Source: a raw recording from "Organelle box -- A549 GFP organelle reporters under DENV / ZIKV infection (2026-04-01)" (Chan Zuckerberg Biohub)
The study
Live A549 human lung adenocarcinoma cells, each well carrying one GFP-tagged organelle marker (SEC61B, TOMM20, EEA1 or CLTA), are imaged in 3D every 6 h on a spinning-disk confocal, uninfected or after adding dengue or Zika virus. The collection allows organelles to be compared across these conditions.

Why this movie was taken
It is one of 17 dengue fields with the TOMM20 marker (wells B3 and B4; this is B4). Companion fields show Zika and uninfected wells; nobody chose this one for what it shows. Left: GFP-TOMM20, mitochondrial outer membrane, as a maximum projection that may not span the whole cell depth (gamma 0.7, fixed contrast, brightest parts can saturate). Right: label-free phase, one plane. Only 4 frames, at 0, 6, 12 and 18 h after the first; filming began a few hours after virus was added, exact delay and dose not given. 0.352 µm per pixel. No channel reports which cells are infected. Cells can move, divide or detach unseen between frames; bleaching, drift and focus are uncorrected. Fields of one well may overlap and are not independent replicates.

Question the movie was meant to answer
In a dengue-exposed well, do the mitochondrial network and the cells' shape, number or position change over 18 h, and if so, how?

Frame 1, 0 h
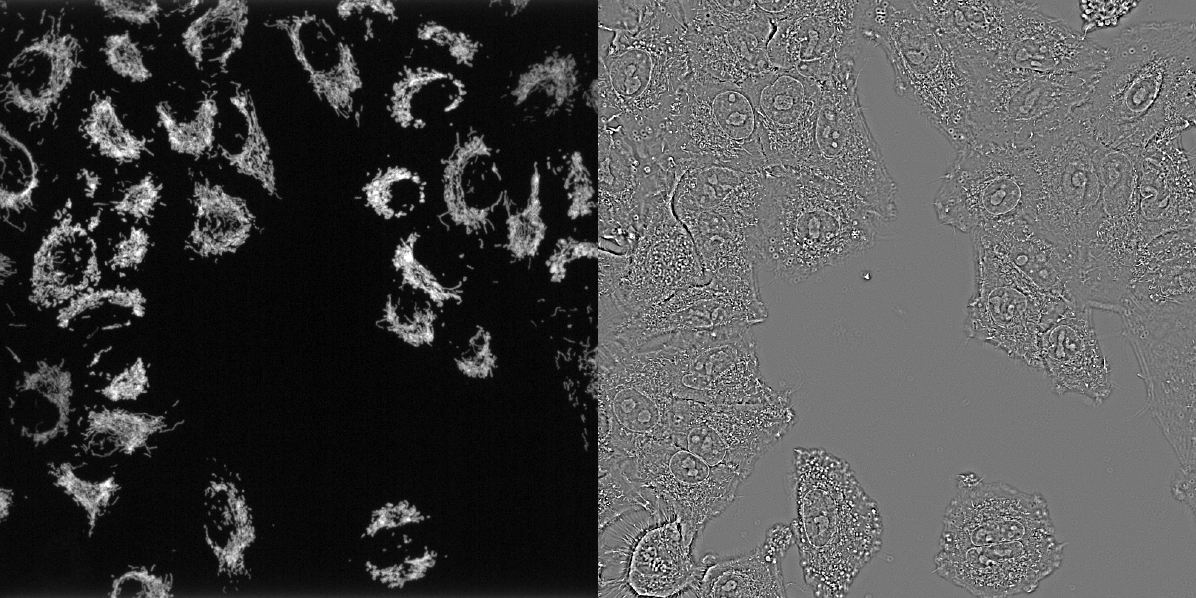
These A549 cells, an epithelial-like lung cancer line, carry GFP on TOMM20, a receptor of the outer-membrane import complex, so the label outlines each cell's mitochondria. Fusion (mitofusins, OPA1) and fission (DRP1) normally balance tubule length, while motors on microtubules spread or gather the network around the nucleus. Dengue replicates on ER membranes that contact mitochondria. In other work it has been reported to elongate mitochondria by impairing DRP1 [PMC12469820], although its protease also cleaves mitofusins, shown in A549 cells without a change in DRP1 levels [PMC4696832], so longer or shorter tubules are both plausible outcomes here.

At this first time point, already a few hours after virus addition, most cells look healthy: they are flat and adherent, with clear nuclei and nucleoli, in two sheets that flank open substrate and already touch through thin lamellae at the top. A few are not: one at the top edge is covered in refractile blebs and has no visible TOMM20, and a spread cell near the bottom is studded with refractile granules, so some stress or death is part of the baseline. Mitochondria are mostly short to medium tubules packed beside the nucleus, often as a one-sided crescent, with a few longer threads reaching outward. Cells already differ: some hold shorter, dot-like mitochondria, and one at the left edge has smooth filaments curving around its nucleus. A rounded cell near the lower left, with retraction fibres, may be dividing or detaching; it has hardly any TOMM20 signal, so its mitochondria cannot be judged. Without an infection marker, none of this variety can be assigned to dengue.

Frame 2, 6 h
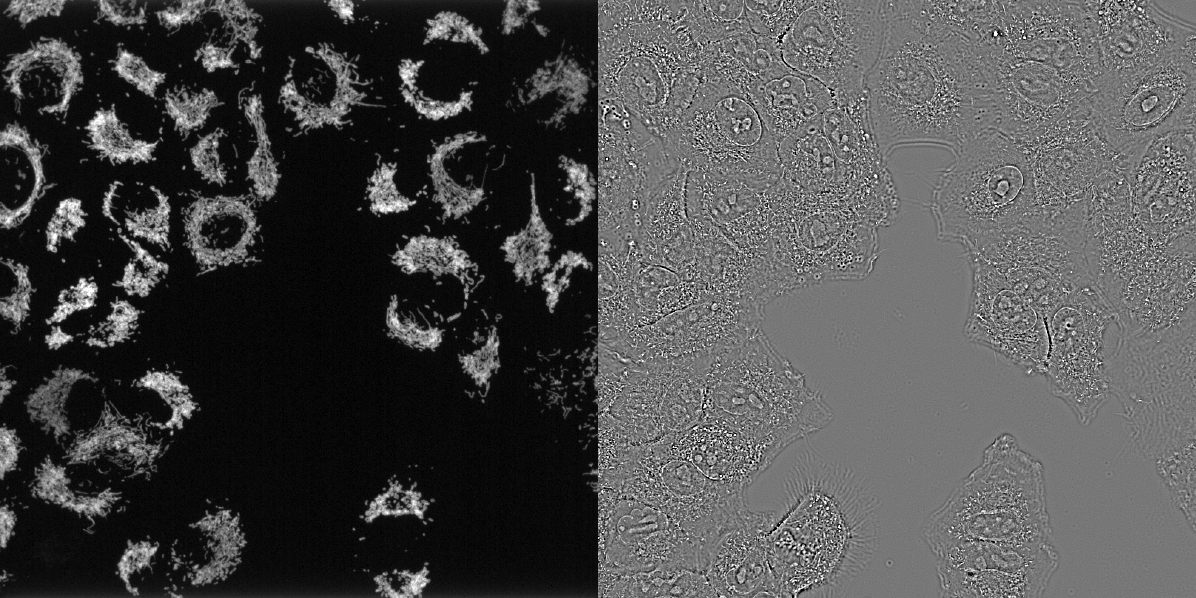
The cells keep crawling and spreading over these 6 h, and the contact between the two sheets, at first only a thin bridge at the top, lengthens by roughly 35 µm as a cell at the border flattens into the gap, with thin lamellae at several free edges. This is ordinary epithelial migration, with little cell loss: only the blebbed cell at the top edge is no longer seen.

The mitochondria rearrange along with their cells. One cell at the inner border of the left sheet has completed an already broad perinuclear network into a full ring, while its upper neighbour has narrowed its tubules into a long bundle, probably along microtubules. In the crowded left sheet several cells hold compact, beaded clusters, but similar ones existed at 0 h and neighbours have shifted, so this is not clear fragmentation. The left-edge cell keeps its long filaments, so there is no uniform response.

Near the bottom, what is probably the formerly spread, granular cell has contracted, leaving retraction fibres, its nuclear outline no longer clear. The earlier rounded cell has probably done the reverse: in its place lies a flat cell with a lobed nucleus and the same near-absence of TOMM20. Contraction could reflect migration, pre-division rounding or stress; dengue cannot be singled out.

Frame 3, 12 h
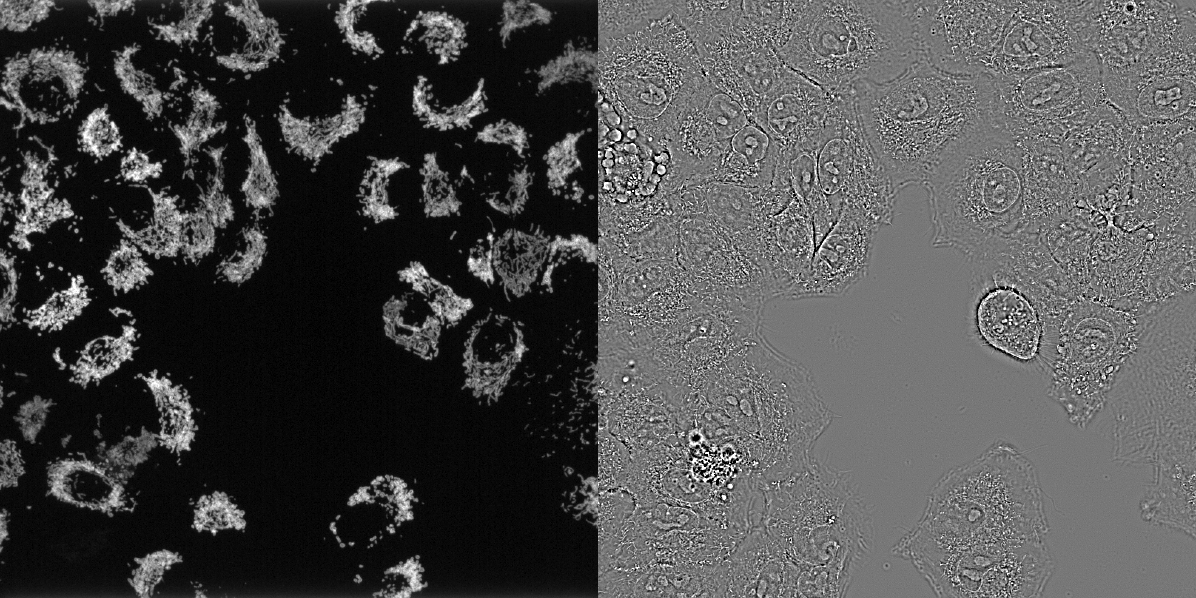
Damage becomes more conspicuous, although most cells stay flat with clear nuclei. At the left edge, a cell or cell remnant is packed with large refractile vesicles or blebs where the long-filament cell lay; that cell's ring has gone, leaving short, clumped mitochondria among and beside the vesicles. In the lower left sheet, a dark granular clump with only dim TOMM20 looks like a dying cell or debris. Inside the right sheet a star-shaped pucker with small blebs has formed between cells, perhaps one retracting or being squeezed out, and a cell at that sheet's tip carries some vesicles at its margin. All could be stress or death, from dengue or from background turnover.

The cells are probably also dividing. In the upper left sheet, where one large nucleus lay at 6 h, two smaller nuclei now sit side by side, each with its own compact mitochondrial cluster, as expected of daughters sharing one network. On the right sheet's free edge one cell has rounded up but keeps tubular mitochondria around a cleared centre, so it may be entering division or loosening its adhesion. The contracted cell near the bottom has apparently respread, making contraction there reversible.

Mitochondria still diverge: the upper-middle cell has lost its long outward threads and a broad, thin cell at the lower right holds shorter pieces, while a right-sheet cell spreads long, separate tubules. The gap narrows slightly at the top, so migration continues.

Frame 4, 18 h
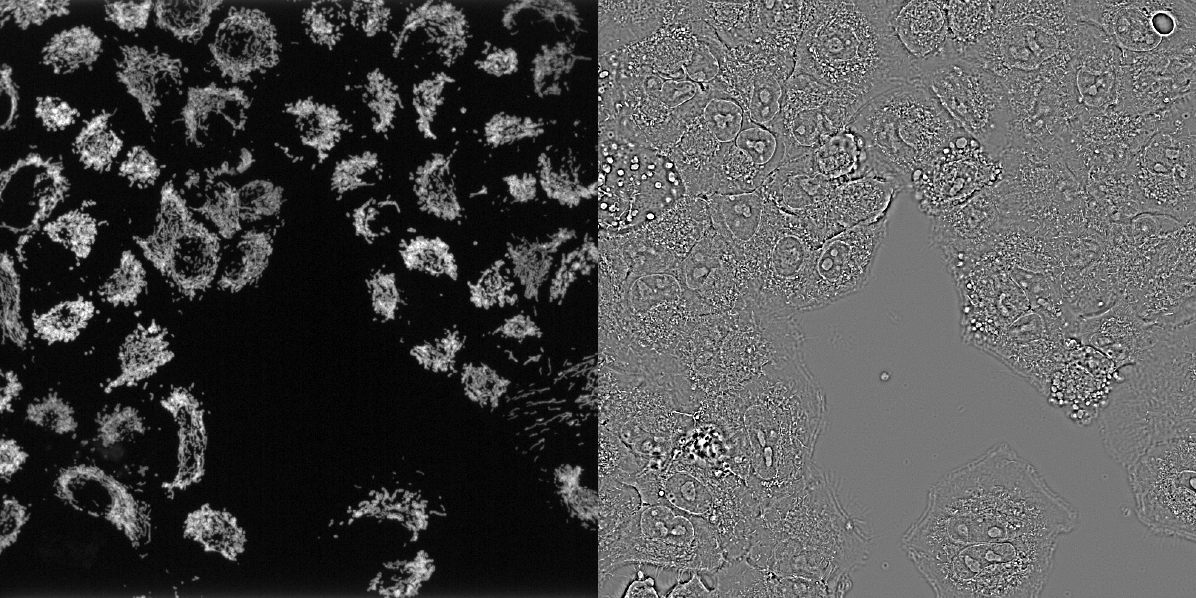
Refractile vesicles or blebs now mark more cells, while the sheet stays attached and still creeps slowly over the open substrate, its upper gap now nearly a point. Several cells along the right sheet's free edge carry them in clusters, largely around the cell margin, with short, compact mitochondria inside. This could reflect swollen endosomes or lysosomes, lipid droplets or blebbing of the membrane, whether from infection or general stress. In the left sheet near the top of the gap, one cell has shrunk into a small body rimmed by blebs, with its TOMM20 partly gathered in a smooth clump; it is probably dying.

The vesicle-filled cell at the left edge is probably alive, because a ring of mitochondria now borders its vesicle-filled area. The dark clump in the lower left sheet persists, but the star-shaped pucker in the right sheet is gone, so that disturbance was short-lived. The edge cell that was round at 12 h is no longer round: two adjoining flat cells with compact networks lie about where it was, so it may have divided unseen, though a respread cell beside a neighbour would look similar.

Mitochondria still diverge. Cells at the left sheet's inner border hold open tubular networks, one ringing its nucleus, and the broad right-edge cell extends long, aligned filaments, yet the upper-middle cell's broad crescent has become compact. Thus 18 h brings local stress and varied remodelling, not uniform elongation or fragmentation; attributing either to dengue needs the uninfected wells and an infection marker.

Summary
A549 mitochondria lie along microtubules around the nucleus. Their form reflects fusion, fission, transport and cell shape, all of which could change when dengue remodels the nearby ER. At 0 h, flat cells in two sheets, already touching at the top, hold mostly perinuclear crescents of short to medium tubules; a blebbed cell and a granular one are present from the start. By 6 h the contact has lengthened by about 35 µm. Some networks have become rings or bundles, a cell near the bottom has contracted onto retraction fibres, and the cell that was rounded at 0 h has probably respread. By 12 h the contracted cell has apparently respread, a right-sheet edge cell has rounded up, a nuclear pair suggests a division in the left sheet, a left-edge cell is full of vesicles, and a dark clump and a transient star-shaped pucker have appeared. By 18 h the gap has narrowed to a point at the top. Vesicles or blebs mark several more cells, mainly on the right free edge, and one left-sheet cell looks to be dying, while other cells hold open networks or long filaments. The sheets grow more crowded, probably through division and inward migration, and most cells stay attached.

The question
Partly. Cell shape and position change: the sheets advance, open substrate falling from about 26 to 21, 18 and 16% of the field, and individual cells contract, round and respread (6 and 12 h). Cell number probably rises: roughly 40 separate mitochondrial networks are visible at 0 h and nearly 60 at 18 h, though crowding makes the counts approximate. No mitosis is caught, but one large nucleus in the left sheet is replaced by two smaller ones between 6 and 12 h. Mitochondria change cell by cell. Over the whole field tubule segments keep much the same mean length (2.2 to 2.3 µm), so there is no uniform elongation or fragmentation; some networks become compact, as expected when daughters share one, and others stay open or gain long tubules. Vesicles and possible death become more conspicuous at 12 and 18 h but were not absent at 0 h. The movie cannot say whether dengue causes any of this: it has no infection marker, and 6 h gaps make cell identity uncertain. Two companion uninfected fields, both from one well, also show gap closure, more networks and bleb-covered cells, with similar tubule lengths in focused frames, so nothing here is shown to be specific to dengue.

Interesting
1. Vesicles or blebs accumulate in a left-edge cell and at a right-edge tip (12 h), then in several right-edge cells (18 h). At 18 h, mitochondria ring the left cell's vesicle-filled area. This could be endolysosomal swelling, lipid storage, membrane blebbing or stress. The accumulation is fairly certain, its link to infection is not, since similar cells occur at 0 h and in an uninfected field. Test: LysoTracker, neutral-lipid and membrane dyes, then dengue NS3 or dsRNA staining, counted against uninfected wells.

2. A broad, thin cell at the lower right shows sparse rods and short threads at 0 and 6 h and shorter pieces at 12 h, but long, aligned filaments at 18 h (mean segment 1.9 µm at 12 h, 3.0 µm at 18 h). This could be fusion, alignment along the cytoskeleton, or a different cell or focal depth. I have low to moderate confidence. Test: minute-scale full-depth imaging with a microtubule label, and photoactivatable matrix GFP to measure fusion.

3. The bottom island keeps what look like two neighbouring nuclei, with mitochondria mostly on their outer sides, from 0 to 18 h. It could be a binucleate cell or a pair of sister cells. The arrangement is likely, its cause a guess. Test: membrane and nuclear labels with frequent imaging.

